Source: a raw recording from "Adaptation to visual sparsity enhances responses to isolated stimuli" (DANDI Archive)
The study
The authors image genetically targeted neurons of the motion-vision pathways in the optic lobe of living, head-fixed Drosophila viewing light and dark patterns. They ask whether and how responses in the ON (brightening) and OFF (darkening) pathways depend on stimulus sparsity, that is, whether contrast changes are rare and isolated or dense.

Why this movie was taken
It is one of many recordings in the collection, not chosen for its content, and may be uneventful. Mi1 neurons (ON-pathway medulla cells) of a female, 2-7 days old, express GRAB-ACh3.0 (brighter = more extracellular acetylcholine at the cells); listed genotype w-/+; GACh3.0/+; R19F01/+. One optic-lobe plane. Top: fluorescence. Bottom: difference from each pixel's median in this clip (grey none, white brighter, black dimmer). The clip is the first 59.62 s of about 15 min: 156 frames, each averaging 5 raw frames (about 0.38 s), timed at 13 frames/s, though the file also carries a conflicting rate of 3. Stimuli, their times and the spatial scale are not recorded. Background was subtracted per frame and the images smoothed; bleaching was not corrected. Speckle is photon noise; paired black and white edges may be tissue motion, and faint stripes stray stimulus light. The view may be rotated or mirrored.

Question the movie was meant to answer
Does the acetylcholine signal at Mi1 cells change during visual stimulation, and if so where, when and in which direction?

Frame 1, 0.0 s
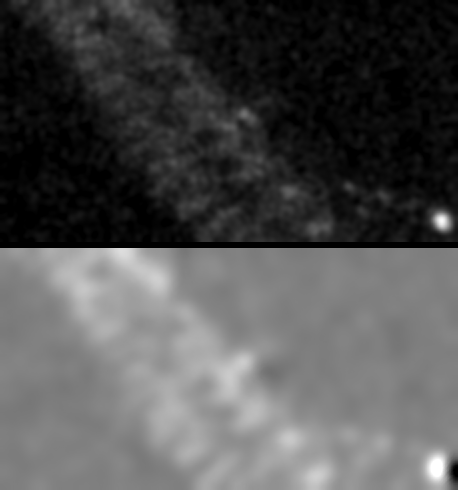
Mi1 neurons repeat once per visual column through the medulla, each spreading arbors in several layers. From other work, light silences glutamatergic L1 input, relieving inhibition of Mi1; Mi1 then depolarises and releases acetylcholine onto T4, the first direction-selective ON cells. GRAB-ACh, a muscarinic-receptor-based sensor in the Mi1 membrane, brightens when extracellular acetylcholine binds. It therefore reports transmitter reaching Mi1 membranes, whether released by Mi1 itself or by cholinergic neighbours, rather than Mi1 voltage or calcium. The experiment asks whether visual contrast changes that pool, and in which layers or columns.

The sensor-bearing arbors form a dim oblique band of neuropil, with two brighter margins that are probably separate Mi1 layers, joined by patchier, dimmer processes. Beyond one end, a few faint puncta lead toward an intense compact body, possibly a soma or neurite bundle in cross-section, though its identity is uncertain.

Nearly the whole band starts above its clip median, most clearly along its margins. Higher acetylcholine could explain this, but so could sensor not yet bleached or a different focal plane. The compact body's paired bright and dark edges show that the tissue sits displaced from its usual position, so this single frame cannot establish a visual response.

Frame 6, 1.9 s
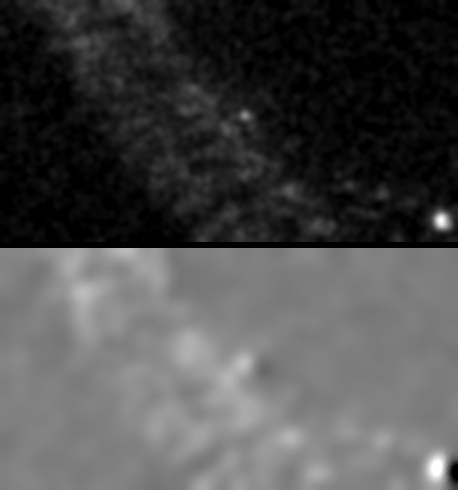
The acetylcholine signal at Mi1 membranes falls over these two seconds while staying above the clip median in patches. The decline is gradual and shared by the whole band: the far end, middle and end nearest the compact body each lose roughly half of their excess, with a few spots on the margin facing that body staying brightest. Such a broad decline argues against one visual column switching off.

If it reflects transmitter, cholinesterase is probably clearing acetylcholine released before or at recording onset, perhaps triggered by the scanning light. Rapid early bleaching would give the same shape. Three of four other Mi1 flies recorded with this sensor also start bright and dim within a few seconds, so the decline is probably tied to the start of scanning rather than to a chance focal drift in this animal.

The compact body stays intense and its paired edges persist, as do those beside the margin's brightest punctum. The tissue has therefore not shifted back sideways, making lateral motion a poor explanation. Without stimulus times, this fall cannot be called a visual response.

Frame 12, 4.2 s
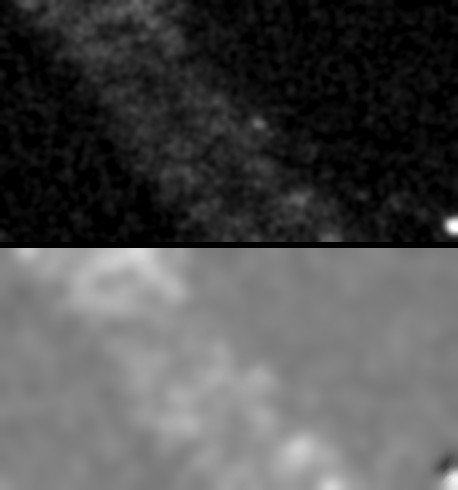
Acetylcholine reaching Mi1 membranes rises abruptly, probably in response to a contrast change over much of the visual field. The signal sinks toward the clip median until about 3.8 s, then jumps within one 0.4 s sample across the band, to about 60% above its median brightness, in both layers and along the whole length. Recruitment of so many columns at once fits a wide-field stimulus releasing acetylcholine from Mi1 and its cholinergic neighbours, and bleaching cannot produce it.

The brain also moves: the margin's bright punctum and the compact body shift together toward the field's edge, and the compact body's light and dark sides swap. However, the arbors are still about as much brighter once that shift is allowed for, and unlabelled tissue beside them stays flat.

Four other Mi1 flies recorded with the same sensor brighten at this same time after recording starts, which chance brain movement cannot explain. In another fly, glutamate at one Mi1 layer falls at that moment. In other work light ON lowers this glutamate signal (PMC6845231), so the change is probably a brightening.

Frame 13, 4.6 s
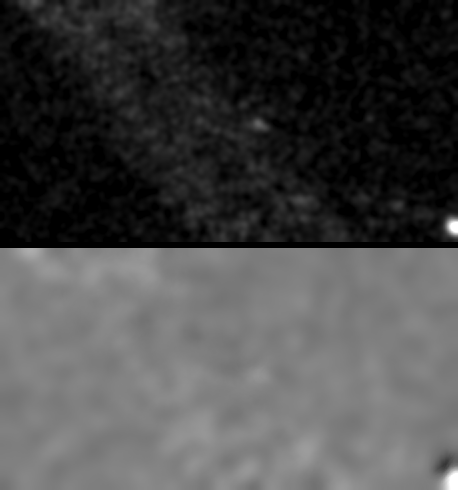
The acetylcholine signal at Mi1 membranes falls as quickly as it rose: within one 0.4 s sample the band keeps only about a fifth of its rise, with weak excess at the far end and near the end closest to the compact body. Cholinesterase clearing a brief release would do this, and the fall shows that the sensor follows transmitter faster here than seconds-scale unbinding would allow.

The tissue barely changes meanwhile. The compact body keeps its displaced position and its brightness, and the margin's bright punctum stays visible while the surrounding arbor dims, so neither a sideways shift nor a uniform drop in illumination explains the loss. A change in depth cannot be seen directly in one plane, but the same brief rise and fall, at the same time, in other Mi1 flies makes it an unlikely cause. The transient is therefore best read as a short pulse of release that ended, as ON-pathway cells give to a contrast step, though the stimulus itself is not recorded.

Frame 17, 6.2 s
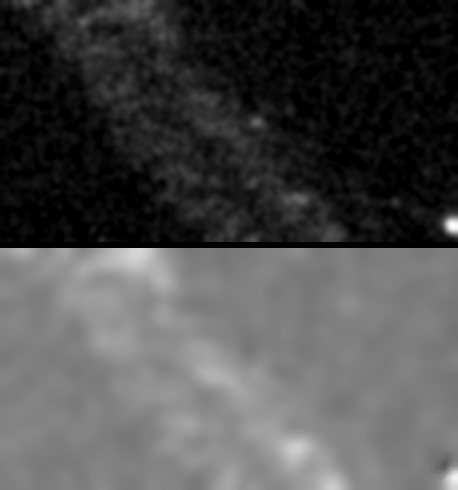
Acetylcholine reaches Mi1 membranes in a second pulse, about 2 s after the first, this time favouring one layer. The band stays close to its clip median until about 5.4 s, brightens in patches at 5.8 s and along most of its length by 6.2 s. The half of the band on the compact body's side gains about 1.6 times as much as the opposite half, most at the far end and near the end closest to the compact body.

Release into that layer, from Mi1 terminals or cholinergic neighbours, would produce this climb, and its spread along the layer means many columns were recruited together. The two halves have nearly equal resting brightness, so a difference in sensor is not the obvious reason for the preference.

Motion is a weak rival: the compact body moves by far less than it did before the first pulse, and the rise persists when that movement is allowed for. Other Mi1 flies brighten at the same time after recording onset, and glutamate at Mi1 falls then in another fly, so this is probably a second visual response to the same kind of wide-field event.

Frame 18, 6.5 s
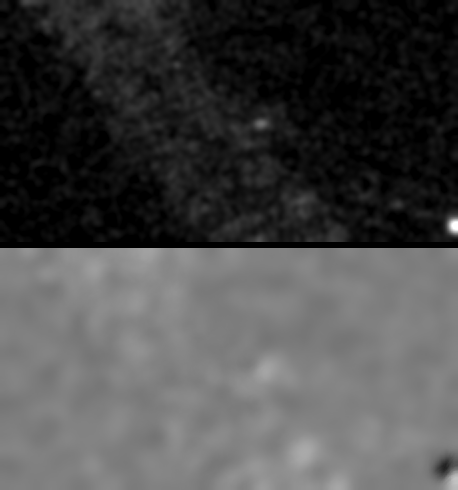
The second pulse at Mi1 membranes decays: within one 0.4 s sample the band keeps a little over a third of its rise. The margin on the compact body's side loses most of its excess, including the strong patch at the far end. Only the area around its bright punctum and the end nearest the compact body stay clearly above the clip median.

Cholinesterase clearing a short release would end the signal this way. The first pulse ended just as fast, so the speed is a property of the release and the sensor in this tissue rather than evidence against transmitter.

The tissue does move as the signal falls: the compact body slides slightly toward the field's edge, the margin's punctum shifts the same way, and the two layers blur into a more even band. A small change in depth may therefore sharpen the loss. It is unlikely to cause it, because the other Mi1 flies also brighten only briefly at this time and each brain moves in its own way.

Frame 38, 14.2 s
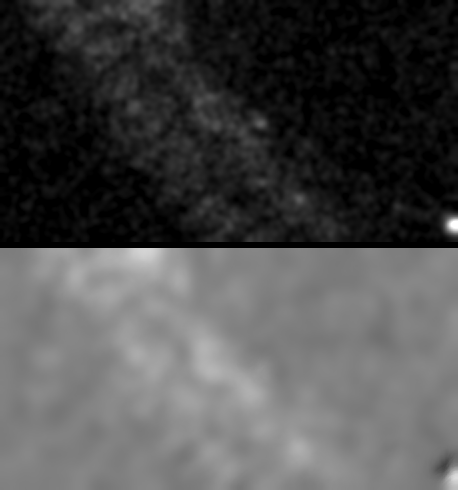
Acetylcholine reaches Mi1 membranes in a regular train of pulses during these eight seconds, as expected if a wide-field stimulus repeats. The band brightens at 8.1, 10.4, 12.3 and 14.2 s, each time for one or two samples, and returns to or just below its clip median in between. Counting the two earlier pulses, the interval is steady at about 2.0 s. At 10.4 and 12.3 s the far end responds most; at 14.2 s the whole length does, with the margin on the compact body's side beside its bright punctum among the strongest stretches.

Many columns rise together, so the drive is probably a flash or other contrast change covering most of the imaged visual field, with release from Mi1 and its cholinergic neighbours. The compact body shows no consistent shift or change in brightness at these pulses, so neither tissue motion nor illumination sets the rhythm.

Other Mi1 flies carrying this sensor brighten at nearly the same times. In a fly with a glutamate sensor on Mi1, one layer dims at each. Light ON lowers glutamate on Mi1 dendrites (PMC6845231), so these are probably ON responses.

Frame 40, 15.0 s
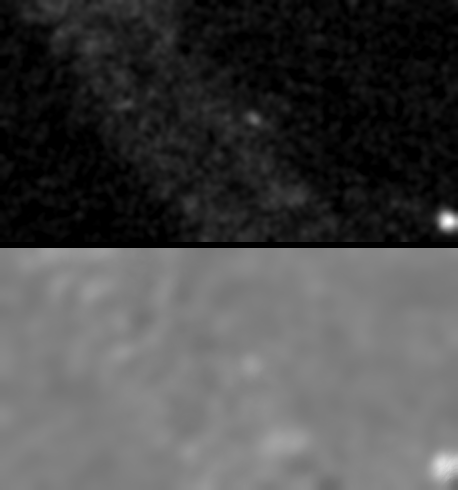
The pulse at Mi1 membranes decays within about 0.8 s, leaving the band ready for the next. A little over half of the rise remains at 14.6 s, and by 15.0 s both layers lie near their clip median. Only a spot near the end closest to the compact body, the margin's bright punctum and a few spots along the far stretch of the opposite margin stay slightly raised. Cholinesterase clearing a brief release is enough to explain this course, which resembles that of the earlier pulses.

The tissue moves during the fall, as the compact body slides back into the field. The punctum nearly vanishes at 14.6 s, then reappears slightly displaced at 15.0 s while the arbors around it keep dimming. Movement within one average probably blurred it, and depth may have changed too. That shift does not set the timing of the pulse: earlier pulses rose and fell with the compact body almost still, and other Mi1 flies show the same pulse at the same time.

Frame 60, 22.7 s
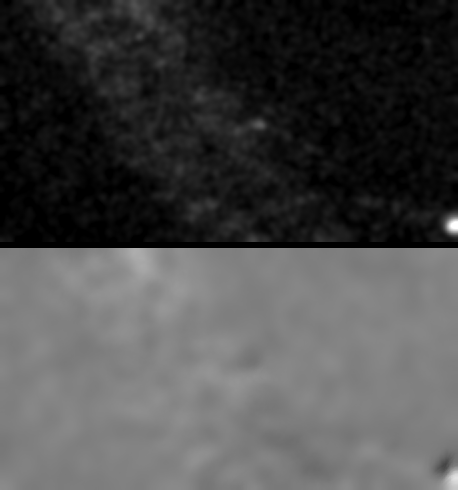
The acetylcholine signal at Mi1 membranes rises once more, 2 s after the previous pulse, and then the train stops. At 16.2 s both layers stand above the clip median, and the excess persists at 16.5 s, most strongly on the margin on the compact body's side toward its near end, where it outlasts the rest of the band. Release across many columns, repeating on the same beat, again fits a wide-field stimulus, and other Mi1 flies brighten at the same time.

By 17.7 s the band is slightly below median and stays there through about 19 s, with no further pulse at the next 2 s mark. Reduced release after repeated stimulation could explain this low level, as could bleaching or focus, since the layers blur at 17.7–18.8 s while the margin's punctum becomes clearer.

From about 21 s the far end and, less strongly, the middle drift above median again, reaching a weak, patchy excess by 22.7 s, while the near end stays at or below it. The compact body slides slightly outward meanwhile. This slow local rise could be transmitter around some columns, but it is small and unproven.

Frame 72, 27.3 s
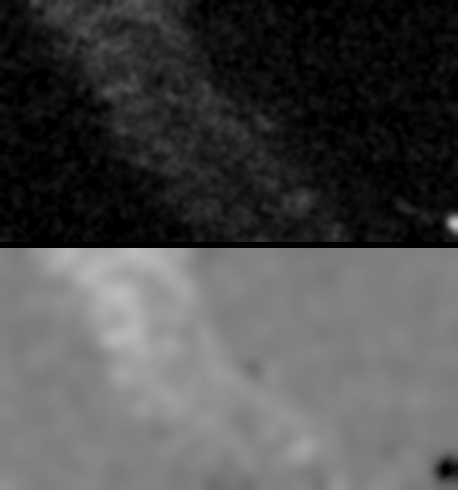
Acetylcholine at Mi1 membranes rises from one end of the band, unlike the earlier pulses that lit its whole length at once. A weak excess in the far end and middle has lasted since about 23 s; then at 26.9 s the far edge brightens strongly, and by 27.3 s the excess has spread along the far half and into the middle, strongest on the margin facing away from the compact body. The near end gains little except for one small peak. In the retinotopic medulla, a contrast edge entering the part of visual space seen by the far columns could recruit them first.

The tissue also moves: the margin's bright punctum is lost among the arbors at 27.3 s, and the compact body slides partly out of the field and dims. Movement may reshape the local pattern, but it does not predict a rise of this kind, because earlier outward positions left the arbors near median. Other Mi1 flies with this sensor also respond within about a second of this time, and glutamate at one Mi1 layer falls then in another fly. A visual origin is therefore the better reading.

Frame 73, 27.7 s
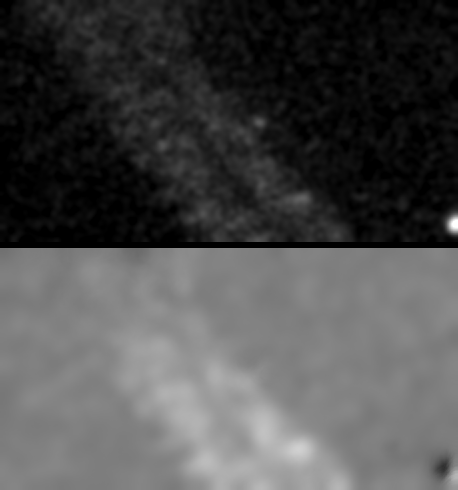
The acetylcholine signal at Mi1 membranes moves along the medulla from the far columns to those nearer the compact body. Within one 0.4 s sample the far end falls back to near its clip median while both layers brighten along the middle and near half, locally to about twice their median brightness, most strongly at the spot close to the band's near end. Because the medulla is retinotopic, an edge crossing the visual field would release acetylcholine in successive columns in this order, and both layers of the same columns respond together.

The far end's quick return is no faster than the decay of the earlier wide-field pulses, so it does not argue against transmitter. The margin's bright punctum reappears and the compact body regains brightness while remaining displaced outward, so the tissue is not still. A uniform change in illumination or bleaching cannot produce opposite changes at the two ends, and unlabelled tissue on either side of the band stays flat. Tilt of the tissue through the focal plane would have to mimic a travelling signal at just the time other Mi1 flies respond, which is unlikely.

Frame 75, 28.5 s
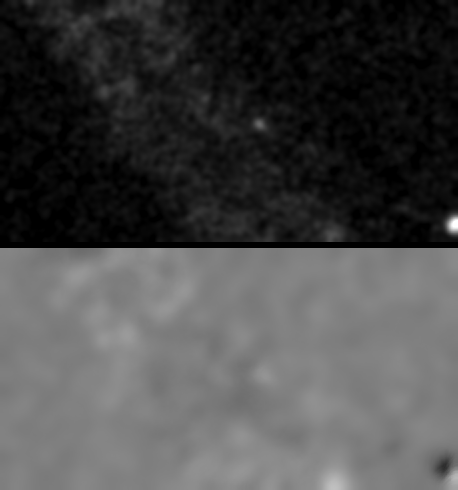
The wave of acetylcholine signal completes its passage and leaves the band at the end nearest the compact body. By 28.1 s the middle has lost most of its excess and only the near end stays bright; by 28.5 s the bright spot there has gone too, leaving one spot at the edge of the imaged band and a weak, patchy return at the far end.

With the previous samples, this makes an orderly far-to-near sequence, its peak advancing bin by bin along the band in a little over a second. An edge crossing the retinotopic medulla would recruit successive columns in that order, each releasing briefly before cholinesterase clears the transmitter. Each stretch fades within about 0.4–0.8 s, as the earlier wide-field pulses did.

Arbors beside the margin's punctum dip below median at 28.1 s, and the punctum sharpens as they dim, so a small depth change may be superimposed. The compact body stays put, however, and sideways motion contributes little. A sweep across columns is the likelier cause; the stimulus direction in visual space is unknown.

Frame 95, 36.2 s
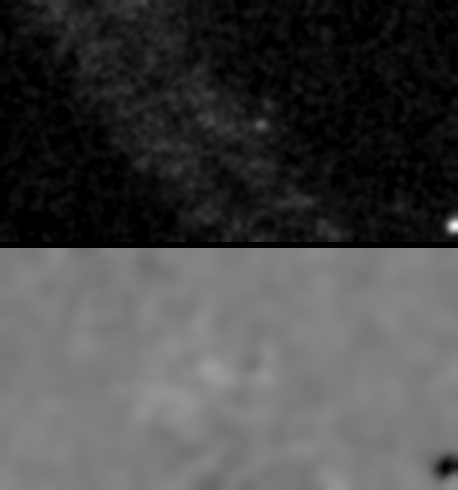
The acetylcholine signal at Mi1 membranes settles near its clip median, with only weak, local departures and no band-wide rise. The last near-end spot is gone by 29.6 s. The far end keeps a faint, patchy excess through about 32.3 s, which is mostly gone by 36.2 s. Meanwhile, the middle of the band gains slightly from about 33.5 s, clearest at 36.2 s beside the margin's punctum and in patches toward the opposite margin.

Acetylcholine accumulating around a group of mid-band columns could produce this gradual rise. Yet it barely exceeds the flicker between samples, and the punctum carries a dark edge while the compact body stays displaced outward and mostly below median. A held shift, perhaps with tilt, could therefore bring mid-band arbors into focus as the far end leaves it.

The quiet is itself informative: the compact body now sits further out than during the wide-field pulses, yet the arbors stay near median. Outward displacement alone does not brighten them. The interval adds no clear visual response, nor a repeat of the far-to-near sequence.

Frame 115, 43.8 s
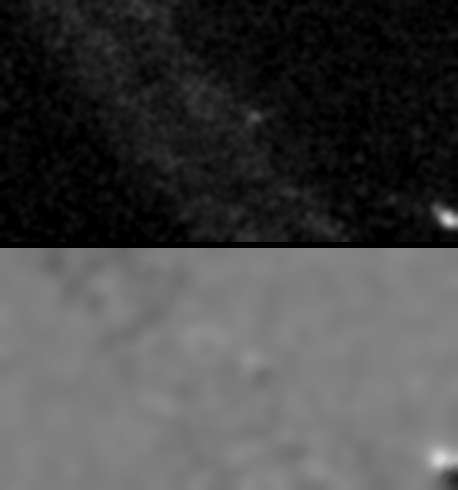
A second wave of acetylcholine signal crosses the Mi1 arbors, this time from near to far. From 36.9 s the end nearest the compact body brightens, building to its strongest at 38.1 s; the middle peaks at 38.5 s, the far half at 38.8 s, and at 39.2 s only the far edge is still bright. The peak passes steadily along the band in about 2 s, as if an edge crossed the retinotopic medulla in the order opposite to that near 28 s and somewhat more slowly. In mid-band the half facing away from the compact body responds more. Other Mi1 flies carrying this sensor respond at 37.7–39 s, and glutamate at one Mi1 layer falls then in another fly, so rocking tissue is an unlikely cause.

Right after the wave, at 39.6 s, the whole band drops below median. The compact body is then still displaced outward, so its later inward slide, furthest at 42.7 s, did not start the deficit. The middle and near end recover toward median, while the far end stays low through 43.8 s, with dark arcs. Less acetylcholine release, bleaching or a change of depth could each hold it there.

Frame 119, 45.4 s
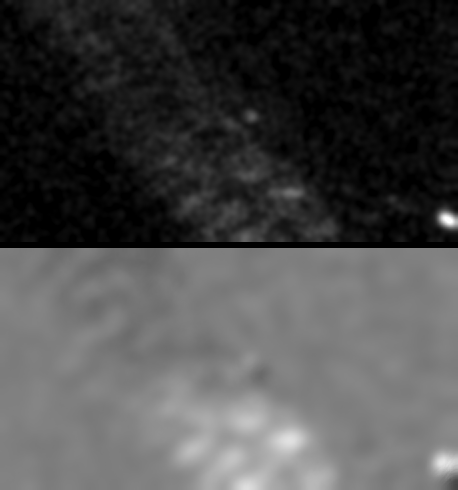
Acetylcholine at Mi1 membranes rises locally, in the half of the band nearest the compact body. Weak patches appear there at 44.2 and 45.0 s, and by 45.4 s both layers and the tissue between them brighten together, the near third to about twice its median brightness. The far half stays below its median. The excess is broken into spaced clumps, perhaps Mi1 arbors in neighbouring columns and layers. A contrast change covering only those columns' part of visual space would drive such release, from Mi1 or its cholinergic neighbours.

Motion does not explain this easily: the margin's punctum stays visible and barely shifts, though the compact body slides slightly outward in the last sample, and the rise persists when that movement is allowed for. Bleaching cannot brighten arbors, and stray light should also lift the unlabelled surroundings, which stay flat. A tilt in depth remains possible. The near end is also where the wave that began near 37 s entered, so this may be the start of another sweep.

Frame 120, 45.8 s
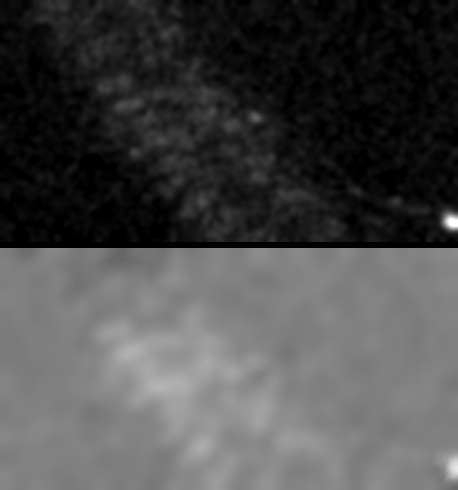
The acetylcholine signal at Mi1 membranes moves inward along the medulla: within one 0.4 s sample the bright clumps near the compact body drop to less than half of their excess, while arbors from the punctum across to the opposite margin rise above median, somewhat more on the margin facing away. The far end is only now returning from below its median.

Activity passing to neighbouring retinotopic columns, as behind a moving edge, explains both changes. The near half's fall matches the decay of the earlier pulses, when cholinesterase and the sensor together cleared about half or more of the signal within one sample, so it is compatible with transmitter leaving those columns.

The tissue also moves: the compact body slides outward, the punctum shifts slightly the same way, and the thin process leading to the compact body becomes traceable. This may change which arbors are sharpest, but the middle still brightens by about 60% once the sideways shift is allowed for. Other Mi1 flies also respond at about this time.

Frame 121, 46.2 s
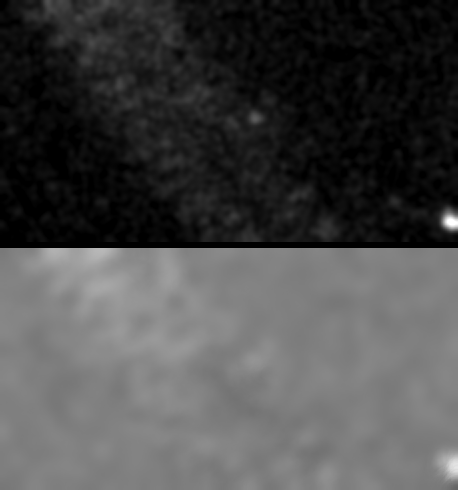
The wave of acetylcholine signal reaches the end of the band farthest from the compact body: the mid-band clumps sink to a faint excess within one 0.4 s sample, while the far end, near its clip median at 45.8 s, becomes the brightest stretch. With the previous two samples, this makes an ordered near-to-middle-to-far sequence in about 0.8 s.

It runs in the same direction as the wave of 37–39 s, about twice as fast, and opposite to that near 28 s. In the retinotopic medulla, edges crossing in different directions or at different speeds would evoke release in these orders. The punctum holds its place and the compact body moves little, so sideways motion contributes little.

Tilted tissue passing through the focal plane would have to reproduce a directed sweep for a third time, and at times when other Mi1 flies respond too. A visual stimulus moving across their receptive fields is therefore the better explanation, although its direction in visual space is not recorded.

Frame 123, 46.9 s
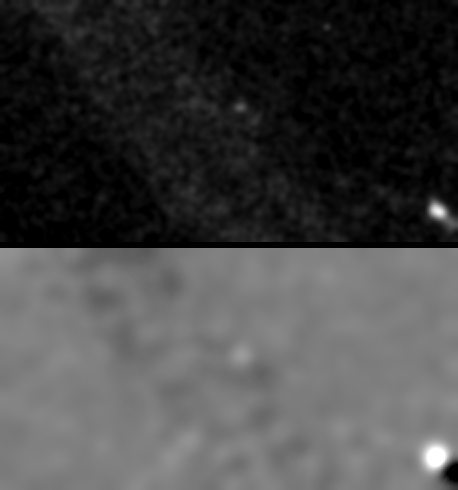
The wave leaves the imaged columns, and the acetylcholine signal at Mi1 membranes drops below its clip median. By 46.5 s the excess is gone except for one spot at the far edge of the imaged band, as if columns beyond the view came next, and the middle shows patches just below median, although the compact body and the punctum have hardly moved. Clearance of a brief release can end the signal this fast, as it did after the earlier pulses.

By 46.9 s the brain has shifted: the compact body lies well inside the field, trailing a thin process, and the punctum has moved the same way. The far end now shows patches clearly below median.

This deficit is not simply displacement. The far end was already this low before the sweep, at several positions of the compact body, and the middle dipped at 46.5 s before the tissue slid. Less acetylcholine after a passing edge could lower the signal, and bleaching or drift in depth could hold the far end down, so it is not clear evidence of an inhibitory response.

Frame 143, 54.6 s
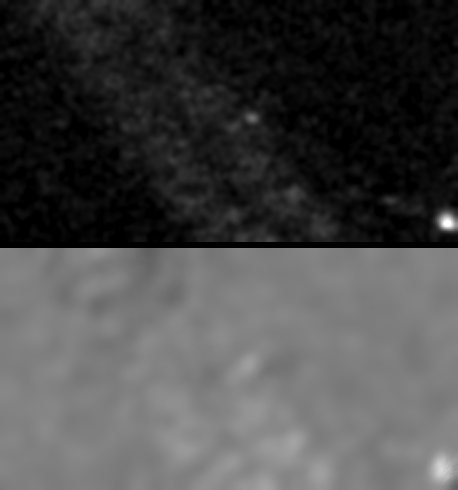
Acetylcholine builds up slowly at Mi1 membranes in the half of the band nearest the compact body. The band lies near or slightly below its clip median at 48.1–49.6 s. A small patch then appears on the compact-body-side margin at 50.8 s, strengthens at 51.9 s and persists more diffusely at 53.5 s; by 54.6 s both layers and the tissue between them brighten in clumps. The growth takes seconds, unlike the abrupt wide-field pulses, and could reflect release around retinotopic columns viewing a slowly changing part of the scene.

The compact body slides inward and back out while the patch persists, so sideways motion alone does not explain it. The layers separate more clearly at 54.6 s, so part of the final increase may be focus. In another fly with a glutamate sensor on Mi1, one layer begins to dim at about 53.5 s, as if L1 input were easing, which favours a visual drive.

The far end keeps dark arcs even when the compact body moves outward, so that deficit is not simply displacement; bleaching, depth drift or low release could contribute.

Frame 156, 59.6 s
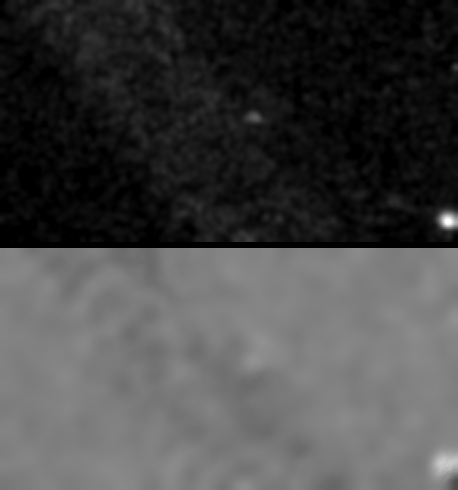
A fourth wave of acetylcholine signal crosses the Mi1 arbors, from far to near, on top of the slow rise in the near half. The near clumps strengthen through 55.4 s. The far edge then brightens at 55.8 s, the far half and middle at 56.2 s, and the near half at 56.5 s, about twice its median brightness; by 56.9 s only a patch at the near edge remains. The order repeats that near 28 s and suggests an edge moving across the retinotopic columns. Other Mi1 flies respond at 55–57 s, and glutamate at one Mi1 layer is low then in another fly.

At 58.9 s the compact body and punctum return to almost their 55.4 s positions and shapes, yet the near arbors now lie near or below median, so sideways position cannot explain their excess.

From 57.3 s the whole band settles slightly below median. Displacement, bleaching or lower acetylcholine could explain this mild deficit. The clip thus shows repeated acetylcholine rises whose timing is shared between flies, so most are probably visual responses, although the stimuli themselves are not recorded.

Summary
Mi1 neurons, repeated once per visual column, carry ON signals to T4 motion detectors by releasing acetylcholine. The sensor on Mi1 membranes reports transmitter from Mi1 and cholinergic neighbours. Here the medulla band starts above its clip median and declines for about 3.5 s, through transmitter clearance, early bleaching or both. Seven brief, band-wide rises follow at 4.2, 6.2, 8.1, 10.4, 12.3, 14.2 and 16.2 s, a steady 2.0 s rhythm, each about 30–65% above the median and mostly gone within 0.8 s. After a quiet spell, four waves travel along the band: far to near the compact body at 26.9–28.5 s, near to far at 37.3–39.2 s and again at 45.4–46.2 s, then far to near at 55.8–56.9 s. Slower rises precede some waves, notably in the near half from about 51 s. The band ends slightly below median.

The brain moves repeatedly, but not in step with the pulses, and the rises remain when sideways shifts are allowed for. I often rejected release because signals fell quickly; since the regular pulses fall just as fast, that argument fails. The 2.0 s rhythm holds at 13 frames/s; at the file's other rate it would be about 8.7 s.

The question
Yes, very probably. Acetylcholine signal at Mi1 rises repeatedly, in both layers, first along the whole imaged band and later as waves across columns. The stimulus log is missing, but four other flies with the same sensor brighten at nearly the same times after recording starts, which chance movement cannot produce. In a fifth fly, glutamate at one Mi1 layer falls at the pulses and around the waves. This opposite sign also argues against a shared light artefact, as do the flat unlabelled surroundings. Because light ON lowers that glutamate signal (PMC6845231), the acetylcholine rises probably mark ON events: repeated wide-field flashes, then moving edges. Which cells release the transmitter, and the stimuli's exact form, remain unknown. The mild dimming after waves is not clear evidence of reduced release.

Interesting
1. Waves cross the band in both directions and at different speeds, about 0.8 to 2 s per crossing. Edges moving over the retinotopic medulla explain this best; tilted tissue is unlikely, given the shared timing. Aligning with stimulus records and mapping receptive fields would give direction and speed, and a mutant sensor that cannot bind acetylcholine would exclude residual motion.

2. The near half brightens in spaced clumps spanning both layers at 45.4 s. These may be neighbouring columns, suggesting that transmitter stays fairly local; they may also simply mark where sensor is dense. Confidence is low. A second-colour membrane marker would normalise for sensor, and single-column flashes with cholinesterase blocked would test spread.

3. The band is brightest near recording onset and then declines, as in three of the four other flies with this sensor. Scanning light could have evoked release, but bleaching is as likely. Restarting scans after dark pauses, in sighted and blind flies, with the mutant sensor as control, would distinguish them.

